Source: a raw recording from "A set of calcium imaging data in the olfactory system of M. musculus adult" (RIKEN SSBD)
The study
The authors use in vivo two-photon GCaMP imaging at several levels of the adult mouse olfactory system to compare activity during nasal airflow with activity during odors at several dilutions.

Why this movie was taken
It is one trial of a series that includes odor and increased-airflow trials; this one is labelled amyl acetate 1:2000 (read from 'aa2000' in the file label). The target is olfactory bulb glomeruli, with signal thought to come from mitral/tufted cell dendrites (inferred); GCaMP variant not recorded. Artificial sniffing, one cycle per 0.6 s (inferred). Stimulus times are not recorded; onset near 43 s is inferred from sampled trials of the series, and the offset is unknown. Both panels show the same 469 x 24 µm strip. Top: gray fluorescence, fixed contrast, lightly smoothed. Bottom: dF/F against the mean of 36-41 s, 4 µm blur; black no change, red +30%, yellow +80%, white +150% or more, blue -25%, cyan -50%. The 270 frames are 0.104 s apart, each the mean of 3 scans, covering 36.0-63.9 s of a 70 s recording. No motion or bleaching correction, so tissue movement or focus drift can appear as dF/F change; detector offset not subtracted.

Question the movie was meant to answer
Does fluorescence in this strip change around odor delivery, where, in which direction, and does it follow the sniff cycle?

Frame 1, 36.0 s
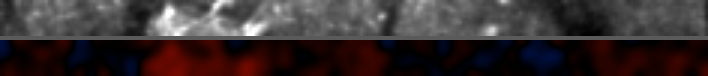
The strip crosses several olfactory bulb glomeruli, the knots of neuropil where axons of sensory neurons sharing one odorant receptor contact mitral and tufted cell dendrites. Each inhalation carries air to the nasal epithelium; receptor neurons fire and release glutamate onto those dendrites, and periglomerular and short-axon cells shape the input through inhibition. Calcium entering the dendrites raises GCaMP fluorescence, so the signal, thought to be mitral/tufted, reports the bulb's output cells rather than the nose itself. In other work, airflow alone locks receptor neurons to the sniff rhythm, at least partly through mechanosensation, so glomeruli can follow sniffing without odor [PMC7378796]. Here artificial sniffing probably fixes that rhythm at 0.6 s, and the trial asks what dilute amyl acetate adds or removes.

The tissue is presumably still in its pre-odor state, about 7 s before the inferred onset. Finely textured neuropil is separated by dark gaps, probably glomerular borders or vessels, and one territory holds bright, branching processes, likely thick dendrites with high resting GCaMP signal. That territory sits about 7% above its own baseline, up to 14% locally, while the other neuropil stays within about 3% of zero. This could be an airflow-driven calcium peak, spontaneous activity or a small tissue shift; one frame cannot separate them.

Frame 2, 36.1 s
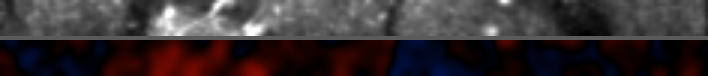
The glomerular tissue shows no clear new event in this tenth of a second, about one sixth of the presumed sniff cycle. The territory with thick, bright dendrites stays about 7% above its baseline, so its elevation is unlikely to be single-frame noise. GCaMP usually takes a few hundred milliseconds to decay, so a calcium rise from the last inhalation would be expected to outlast this interval, but a small, lasting tissue shift would look the same.

The neuropil across the narrow dark gap from that side stays within 1% of baseline as a whole, with only a patch beside the gap slightly low. This dip is no larger than the patchy flicker elsewhere, so it isn't evidence of inhibition. If airflow drives the bright territory, its signal should fall and rise again about every 0.6 s.

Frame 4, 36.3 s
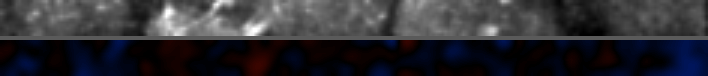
The bright-dendrite territory gives up most of its raised calcium signal, as the sniff account predicted. It fades from about 7% through 5% at 36.2 s to 1% by 36.3 s, leaving only a small patch around one thick bright process above zero, and the neighbouring neuropil on the same side of the gap fades with it. Probably receptor input wanes between inhalations, pumps and exchangers clear dendritic calcium, and GCaMP releases what it bound; periglomerular inhibition might shorten this phase, but nothing here shows it. The processes keep their shape and place, which argues against sideways tissue movement, though a slight focus shift remains possible.

The far-end neuropil falls as well, and further, from about 3% above baseline at 36.0 s to 4% below, so more than one glomerulus shares this declining phase. Across the gap, the neuropil dips slightly at 36.2 s and is already turning back, so the glomeruli need not bottom out together. One fall is not a rhythm: an airflow-driven signal should rise again within the next few tenths of a second.

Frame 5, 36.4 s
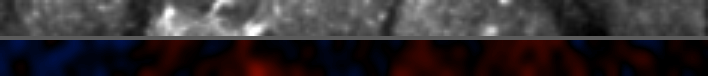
The glomerular neuropil across the narrow gap from the bright dendrites may be starting a weak calcium rise. It moves from just below baseline to about 3% above it, fairly coherently over most of its width, while the patch around the thick bright process strengthens from 2% to 5%. Receptor axons driven by the next inhalation could be releasing glutamate onto these dendrites again, about 0.3-0.4 s after the raised state of the bright territory, so a peak near 36.6-36.7 s would fit the presumed cycle. The neuropil across the gap did not share that earlier raised state, so the two may differ in timing, as glomeruli do in other work, or this may be noise.

The glomerular tissue at the opposite end is still falling, to about 3% below baseline, which argues against a uniform brightness change, though uneven focus drift remains possible. The far-end neuropil has turned from 4% below baseline to 1% above, so its dip was probably the low point between two inhalations.

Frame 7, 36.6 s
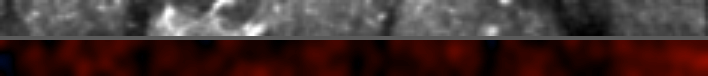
Glomeruli along nearly the whole strip now gain calcium together, as a shared inhalation would produce: receptor axons driven by airflow release glutamate onto mitral/tufted dendrites in many glomeruli at once. The weak rise across the narrow gap at 36.4 s now looks like the leading part of this event. That neuropil reaches about 7% at 36.5 s as the far end jumps to 9% above baseline; by 36.6 s the opposite end has climbed from 3% below baseline to 5% above, while the neuropil across the gap eases slightly and the far end stays strongest. Staggered timing could reflect different receptor input or local inhibition, but differences of one frame are near the noise.

The bright-dendrite territory rises only weakly, to about 5%, about 0.5 s after its earlier raised state. This roughly fits a 0.6 s sniff, although the earlier state was less widespread. The dark gaps change least, favouring a neuropil source, yet uncorrected detector offset would also mute them, so focus drift remains possible.

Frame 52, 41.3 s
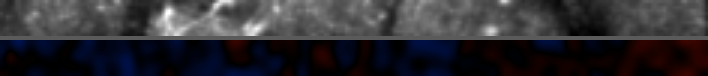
The glomeruli are following the sniff rhythm before any odor. The strip-wide rise of 36.6 s was the first full cycle in view, and the far end peaks again about every 0.6 s, near 37.2, 37.8, 38.4 and on to 40.8 s, swinging by roughly 8%. Neuropil in the other territories follows the same beat with swings near 5%. Each artificial inhalation probably drives receptor axons through airflow alone, and dendrites clear much of that calcium before the next one. The glomerulus across the narrow gap peaks about 0.05 s before the far end and the opposite end about 0.1 s after it; such steady offsets fit glomerulus-specific input latency better than one common brightness change.

The latest low phase, at 41.0-41.2 s, takes the tissue 4-8% below baseline, deepest in the bright-dendrite territory and the far end, and the far end is back above baseline by 41.3 s. Because baseline averages many cycles, such dips mark the gap between inhalations and needn't mean active inhibition. Peaks after 36.6 s are mostly smaller, so sniff drive may vary or adapt. The sites keep their place, but small rhythmic focus changes could still contribute.

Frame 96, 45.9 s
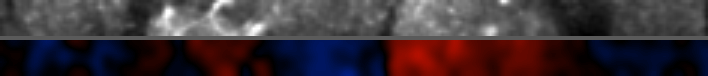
One glomerulus, across the narrow gap from the bright dendrites, has become selectively active, probably because its receptor axons are sensitive to amyl acetate and now excite its mitral/tufted dendrites. A weak rise of about 5% at 43.8 s is followed by a jump to 28% at 44.4 s, roughly 1.4 s after the inferred onset. Pulses of 24% at 44.9 s and 26% at 45.6 s follow at the sniff interval, locally exceeding 40%, on a floor of about 11% that never clears. The rise stops sharply at the glomerulus's borders while the neuropil holds its place, which favours local activity over focus drift.

The rest of the strip registers the switch differently. The opposite end gives a brief rise to 8% at 43.6-43.7 s, perhaps a small flow step when the valve opens, since the same glomerulus responds strongly at that time in an increased-airflow trial. The bright-dendrite territory, already sliding from 42.7 s, sinks to about 17% below baseline at 44.0 s, then returns to baseline by 44.4 s and slightly above. The neuropil between them and the gap is about 5% low by 45.9 s. Lateral inhibition through short-axon and periglomerular cells could cause such dips, but so could reduced receptor input. The far end merely keeps its sniff rhythm.

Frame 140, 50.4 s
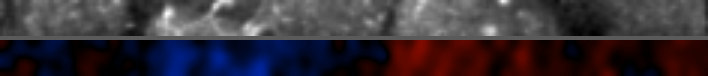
The glomerulus across the narrow gap is still excited about 7 s after the inferred odor onset, but less strongly than at first, so receptor input or its effect is probably adapting. Its largest pulse, 34% at 46.2 s, gives way to 9-12% near 48 s and then 18-19% at 49.1 and 49.8 s, while the floor between pulses falls from about 11-14% to 1-5%. In other work, weaker glomerular responses after prolonged odor trace mainly to the sensory neurons [PMC4585128]. Pulses still come about every 0.6 s, so the odor response follows the sniff; the latest falls from 19% to 5% by 50.1 s and rises again to 10%.

The bright-dendrite territory declines to about 12% below baseline at 50.2-50.3 s, deeper than its brief 41 s dip. Its sniff peaks now arrive nearly 0.2 s later in the cycle than before odor, while the far end keeps its timing. Inhibition driven by the active glomerulus could remove the early part of each airflow response, or this territory's own receptor input may come later. Bleaching or steady focus drift could lower the level but would hardly shift its phase. The far end shows no sustained odor response.

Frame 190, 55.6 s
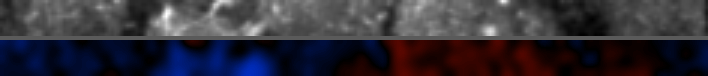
The glomerulus across the narrow gap keeps responding in sniff-timed pulses about 12 s after the inferred odor onset. Since 50.4 s most have peaked at only 10-17% and fallen almost to baseline between inhalations, so the early drive has clearly adapted. Then one stronger burst stands out: calcium jumps from 10% at 55.0 s to 21% at 55.1 s and 23% at 55.2 s, about 40% in the most active parts, and decays to 5% by 55.6 s. A fast rise and slower fall suit a burst of receptor input to mitral/tufted dendrites, followed by calcium clearance and GCaMP's own decay. It is the largest pulse since 46.2 s but smaller than that one; a change in odor flow or chance variation could explain it.

The bright-dendrite territory stays mostly below baseline but rises from about -10% to -2% at 55.3 s before sinking again, a later airflow response that keeps its delay behind the far end. The opposite end, near baseline at 50.4 s, now sits about 4-7% low, and the neuropil beside the gap 1-6% low. This wider dimming weakens my case for inhibition specific to the bright territory; broad inhibition, reduced receptor input or focus drift could each explain it.

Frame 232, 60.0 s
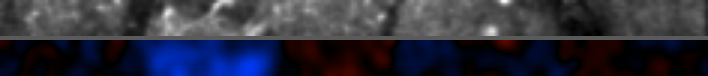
The glomerulus across the narrow gap has lost its odor-driven excitation. After the 55.2 s burst its calcium falls to baseline by 55.9 s, and then runs about 4% below it, with only a weak sniff swing of about 4%, much like its pre-odor rhythm. So abrupt an end suggests that amyl acetate stopped near 55.5 s and left airflow drive alone, although its timing is not recorded.

The neighbouring neuropil, between that gap and the bright dendrites, switches the other way at the same moment: from about 4% low on average during odor it rises to 5% above baseline at 55.8 s. It stays slightly raised, peaking at about 6% at 59.3 s, and again peaks close to the far end in the sniff cycle. Bleaching cannot reverse like this; release from lateral inhibition or a return of receptor input could. The opposite end gives a brief 6% rise at 55.9 s, perhaps a flow step as the valve closes.

The bright-dendrite territory shows no such release. It falls from about -5% at 57.1 s to -20% by 58.0 s and then swings between -10% and -22%. This later fall also occurs in an increased-airflow trial at nearly the same time, so inhibition from the odor-activated glomerulus explains it poorly; reduced tonic input or a state change remain possible.

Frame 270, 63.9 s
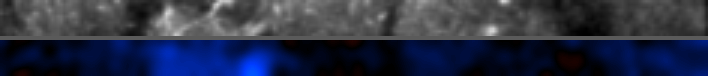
The glomerulus across the narrow gap continues on weak airflow drive, without the raised calcium floor it held during odor. Its sniff swing has stayed near 4%, and one larger cycle now stands out: from about 5% below baseline at 63.3 s to 5% above at 63.5 s, then back by 63.9 s. That is less than half the largest odor pulses, so odor added to the pulses as well as lifting the floor.

The bright-dendrite territory rises about a frame later, from roughly -22% to -10% at 63.6 s, and the far end recovers from about -9% to near zero. This shared 0.6 s rise and fall suits a common inhalation and shows that the bright territory has not lost its airflow drive, although its level stays low. The deficit removes a similar fraction of the signal across the whole territory and stops sharply at its border with the neighbouring neuropil. Reduced tonic input or inhibition would do this; focus drift would more likely change its structure unevenly. The neighbouring neuropil remains slightly above baseline on average, so its lift outlasts odor by several seconds, though its cause remains unproven.

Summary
Inhaled air and odor excite receptor axons, which release glutamate onto mitral/tufted dendrites in each glomerulus; local interneurons shape that input, and GCaMP reports dendritic calcium. Before odor (36.0-43 s) the glomeruli followed a 0.6 s rhythm, with swings of about 5-9%. From 43.8-44.4 s, the glomerulus across the narrow gap from the bright dendrites became active: sniff-timed pulses of 24-34% by 46.2 s on a floor near 11%, adapting to mostly 10-19% on a floor of a few percent after 47.5 s. After a last 23% pulse at 55.2 s it returned to baseline by 55.9 s, and then to a weak rhythm of about 4%. The neuropil beside it did the reverse, about 4% low during odor and slightly raised from 55.8 s. The bright-dendrite territory dipped to -17% at 44.0 s, recovered, drifted down, and fell to about -16% on average after 57 s. That late fall also occurs in an increased-airflow trial, so it isn't an odor effect.

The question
Yes, with limits. Fluorescence rises in one glomerulus, from 43.8-44.4 s until about 55.6 s. In the increased-airflow trial the pattern differs: the two end glomeruli respond most, by over 40%, and this glomerulus reaches only about 18%. The selectivity, sharp border and nearly still tissue therefore favour an amyl acetate response, though a single odor trial without recorded stimulus times cannot prove it. The signal does follow a sniff-like cycle: every glomerulus oscillates at 0.60 s throughout, well above neighbouring frequencies, and odor roughly doubles the swing in the responding one. Glomeruli peak at different, repeatable moments, which argues against one common movement, but without an airflow trace the inhalation phase is unknown and a small motion contribution remains possible.

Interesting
First, odor shifts sniff timing where it does not excite. The bright-dendrite territory peaks nearly 0.2 s later in the cycle during odor, and the neuropil beside it about 0.1 s later; the far end keeps its phase, and both move back afterward. In the airflow trial the shift is only about 0.05 s. Inhibition by the active glomerulus could cut the early part of each response, or their own receptor input may be delayed. Confidence is moderate that the shift is real and low for its cause; recorded sniff phase, repeats, other dilutions and imaging of glutamate input would decide.

Second, the adjacent neuropil lifts within about 0.3 s of 55.5 s, as odor excitation ends; the airflow trial shows no such lift. Release from lateral inhibition would fit, but in other work suppressed mitral/tufted calcium nearly always came with reduced glutamate input [PMC8059884]. Confidence is low; glutamate imaging, then silencing short-axon cells, would separate these.

Third, the bright-dendrite territory loses signal after 57 s in both trials, by a similar fraction throughout and ending at a sharp border. This could be a glomerulus-specific loss of tonic drive after any stimulus. Confidence is low; trials with no stimulus and a calcium-insensitive reference would test whether it follows the stimulus or merely the recording clock.

